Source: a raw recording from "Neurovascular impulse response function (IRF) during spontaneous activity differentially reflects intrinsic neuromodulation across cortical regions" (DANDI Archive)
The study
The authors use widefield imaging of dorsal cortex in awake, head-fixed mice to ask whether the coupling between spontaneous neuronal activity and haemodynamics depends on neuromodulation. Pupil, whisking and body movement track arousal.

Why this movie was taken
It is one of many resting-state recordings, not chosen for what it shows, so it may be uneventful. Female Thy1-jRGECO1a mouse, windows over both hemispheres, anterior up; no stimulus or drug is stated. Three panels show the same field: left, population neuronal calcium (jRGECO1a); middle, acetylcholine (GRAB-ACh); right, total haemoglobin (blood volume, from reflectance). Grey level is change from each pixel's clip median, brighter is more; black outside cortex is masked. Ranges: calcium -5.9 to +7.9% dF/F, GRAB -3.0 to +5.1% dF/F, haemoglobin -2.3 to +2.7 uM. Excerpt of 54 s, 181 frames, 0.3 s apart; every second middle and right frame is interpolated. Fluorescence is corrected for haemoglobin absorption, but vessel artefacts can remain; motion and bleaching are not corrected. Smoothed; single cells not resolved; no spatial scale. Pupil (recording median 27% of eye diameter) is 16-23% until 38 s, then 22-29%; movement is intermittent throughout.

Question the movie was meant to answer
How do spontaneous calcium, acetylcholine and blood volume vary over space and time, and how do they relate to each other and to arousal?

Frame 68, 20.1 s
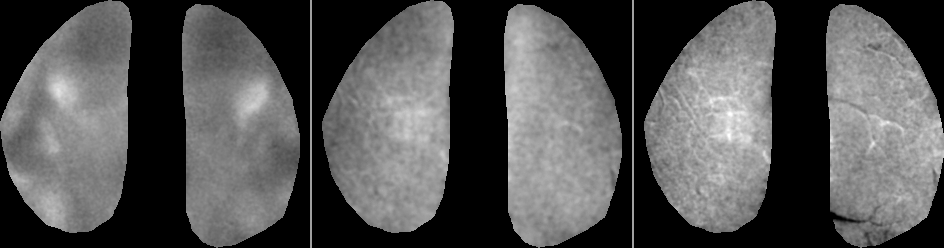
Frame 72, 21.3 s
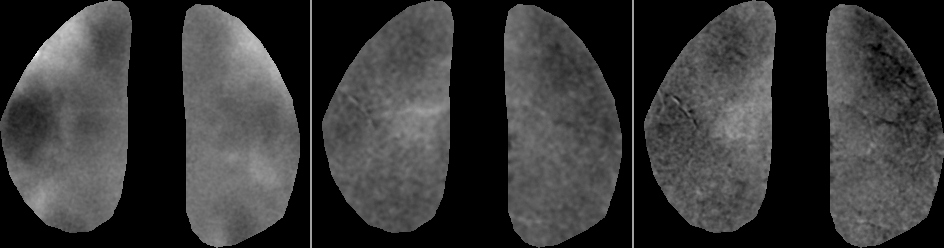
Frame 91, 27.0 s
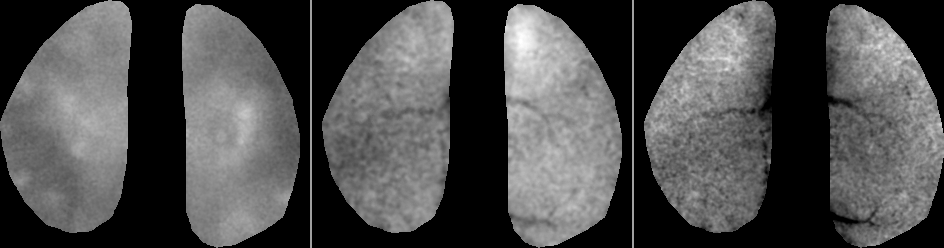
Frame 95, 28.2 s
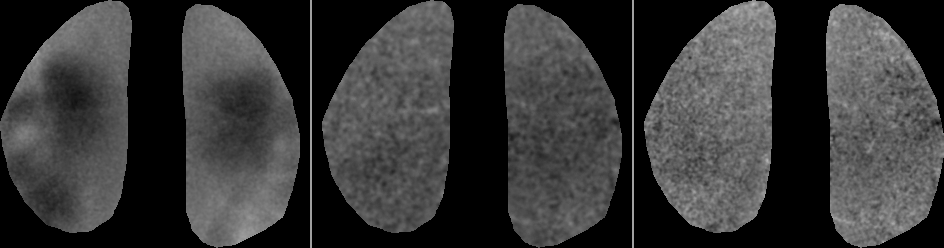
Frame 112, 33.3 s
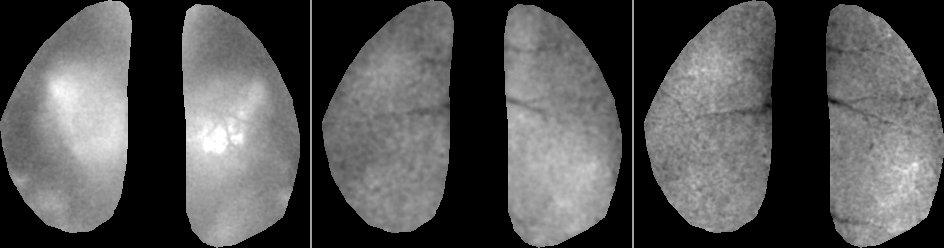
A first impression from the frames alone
The same territory fires harder but dilates less during the high-arousal event. Seen: moderate medial firing at 19.8 s is followed by a distinct local blood-volume rise at 20.1-20.4 s. At 38.4 s that territory belongs to a much stronger burst, yet its blood volume at 39.9 s is only weakly raised, while the opposite medial patch and its branching vessel respond clearly. Since this tissue responded at 20 s, a permanently weak vessel bed is not enough. Inference: coupling gain may fall when movement, acetylcholine and pupil rise, perhaps through noradrenergic constriction, vascular pressure or venous emptying, although the opposite patch escaped. Two events cannot separate this from chance, and the early haemoglobin signal is mixed with movement-related vein emptying.

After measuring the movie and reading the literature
Weaker blood response is mostly a whole-cortex difference
A patch of mouse cortex showed a smaller rise in blood volume during a stronger, more aroused burst of activity, but much of the difference was shared by the whole cortex, so these two bursts do not show that the patch's own coupling weakened.

When neurons in a patch of cortex fire, nearby vessels usually dilate and blood volume rises about a second later. The first reader saw a left medial patch seem to break this: a moderate burst near 20 s gave a strong rise, a stronger burst near 38 s, with wide pupil and high acetylcholine, a weak one.

First, what could not be settled. Norepinephrine and blood pressure were not recorded here and nothing was blocked, so no mechanism is tested. One check also went against my reading: if the patch's total calcium is used and only haemoglobin is referenced to the rest of cortex, the later burst responds less with 5 of 5 references, though this rests on one partly clipped sample and fits poorly.

The raw difference is real for this one pair: calcium 4.30 and 6.95%, haemoglobin 2.30 and 0.90 uM, or 0.44 and 0.13 uM per percent. It is not made by median subtraction, since rises were measured. Frame choice exaggerated it: 39.9 s is interpolated and past the peak at 39.6 s. Clipping at 20.4 s instead hides some of the first response.

Much of the difference is not local. At 20.4 s, 95% of parenchyma pixels exceeded 0.5 uM, and the cortex-wide mean was 1.38 uM against 0.16 uM at 39.6 s. Global calcium predicts neither. Comparing patch with reference in both signals, a kernel learned outside the bursts gives a later slope equal or higher with 4 of 5 references; the posterior reference gives a large fall. Simple peak ratios fall with 3 of 5 and rise with 2. So these data neither show a local loss nor prove equal gain.

The broader test is less ambiguous. In none of 6 movies does local gain fall significantly with pupil, by events or by low- against high-pupil slopes. Uncorrected gain does so clearly in 1 of 6 by events, and at the margin in another. These clips are short, so a modest effect could be missed.

The reader's inference of a locally failing coupling is therefore not supported. A cortex-wide vascular difference is the likelier main cause; constriction during arousal, the source study's general result, and movement-linked vein emptying and rebound both remain possible. The nearest paper opened already splits cortical haemodynamics into local and pupil-linked global parts. Little is new beyond a caution: two bursts in raw blood volume cannot measure local coupling. Full recordings with norepinephrine sensing would decide.

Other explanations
1. Local gain truly lower at 38.4 s (about 20%). For: 3 of 5 peak-gain references, the total-calcium model, f69 clipping that hides part of the first response. Against: 4 of 5 kernel references, and 0 of 6 movies with a significant local fall with pupil.
2. Arousal-linked vasoconstriction reducing the global response at 38.4 s (about 40% as that cause; nested with the best explanation). For: the record's abstract reports it with NE. Against: no NE signal in this movie; in the one NE movie opened (rec_16137798) gain shows no relation to the sensor (event rho 0.15 and 0.16, p 0.61 and 0.43; slope p 0.17 and 0.49); it does not explain the surge above prediction at 20.4 s.
3. Movement-linked vein emptying or pressure (about 35% as that cause). For: medial veins at -1.91 uM at f127, still -0.84 at f131, but -1.05 rebounding to +2.3 at f67-69. Against: other vein dips of -1.2 to -1.3 precede global changes from -0.05 to +0.98 uM.
4. Motion or display artefact at f69 (about 10-15%). For: one real sample, partly clipped. Against: the patch stays above the global mean for about 3 s.
5. Response saturating at high calcium (about 15%). For: total-calcium model. Against: local response not below prediction with 4 of 5 references.

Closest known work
Nearest opened: PMC4922613 (passages). In awake mouse visual cortex haemodynamics is a local component plus a large global one that varies and correlates with pupil. Same: additive split. Differs: stimulus-driven, visual cortex, no simultaneous calcium. Left as new: only that simultaneous calcium allows the split to be tested per burst, here in one pair.
Source record, dandiset 001543 (opened): prediction failure at high arousal; same data, an NE result.
PMC11209646 (passages): arousal relates differently to voltage and haemodynamics by region, with dissociation in prefrontal cortex during movement.
PMC10592480 (passages): neural events followed by HbT rises in almost all regions.
PMC10371106 (passages): noradrenergic ablation both attenuates and potentiates functional hyperaemia.
PMC5816345, PMC4131012 and PMC3519408 could not be opened; leads only.

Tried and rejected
Equal local gain as a firm claim: dropped, because it depends on the reference and on subtracting global calcium too. Gain by calcium area: reference-dependent. Global-event gain against pupil: 9-13 events per movie, rho -0.52 to +0.34, too few. Left-minus-right: right sign, weak fit. Gain against acetylcholine: local kernel slope was HIGHER at high acetylcholine in main (0.86 to 1.18, p 0.02) and rec_16137738 (0.89 to 1.17, p below 0.01), not significant in the other two 2-hemisphere runs of these mice nor in rec_16137727; opposite to the reader's idea, but uncorrected for many tests. Not possible here: NE in this mouse, adrenergic blockade, blood pressure.

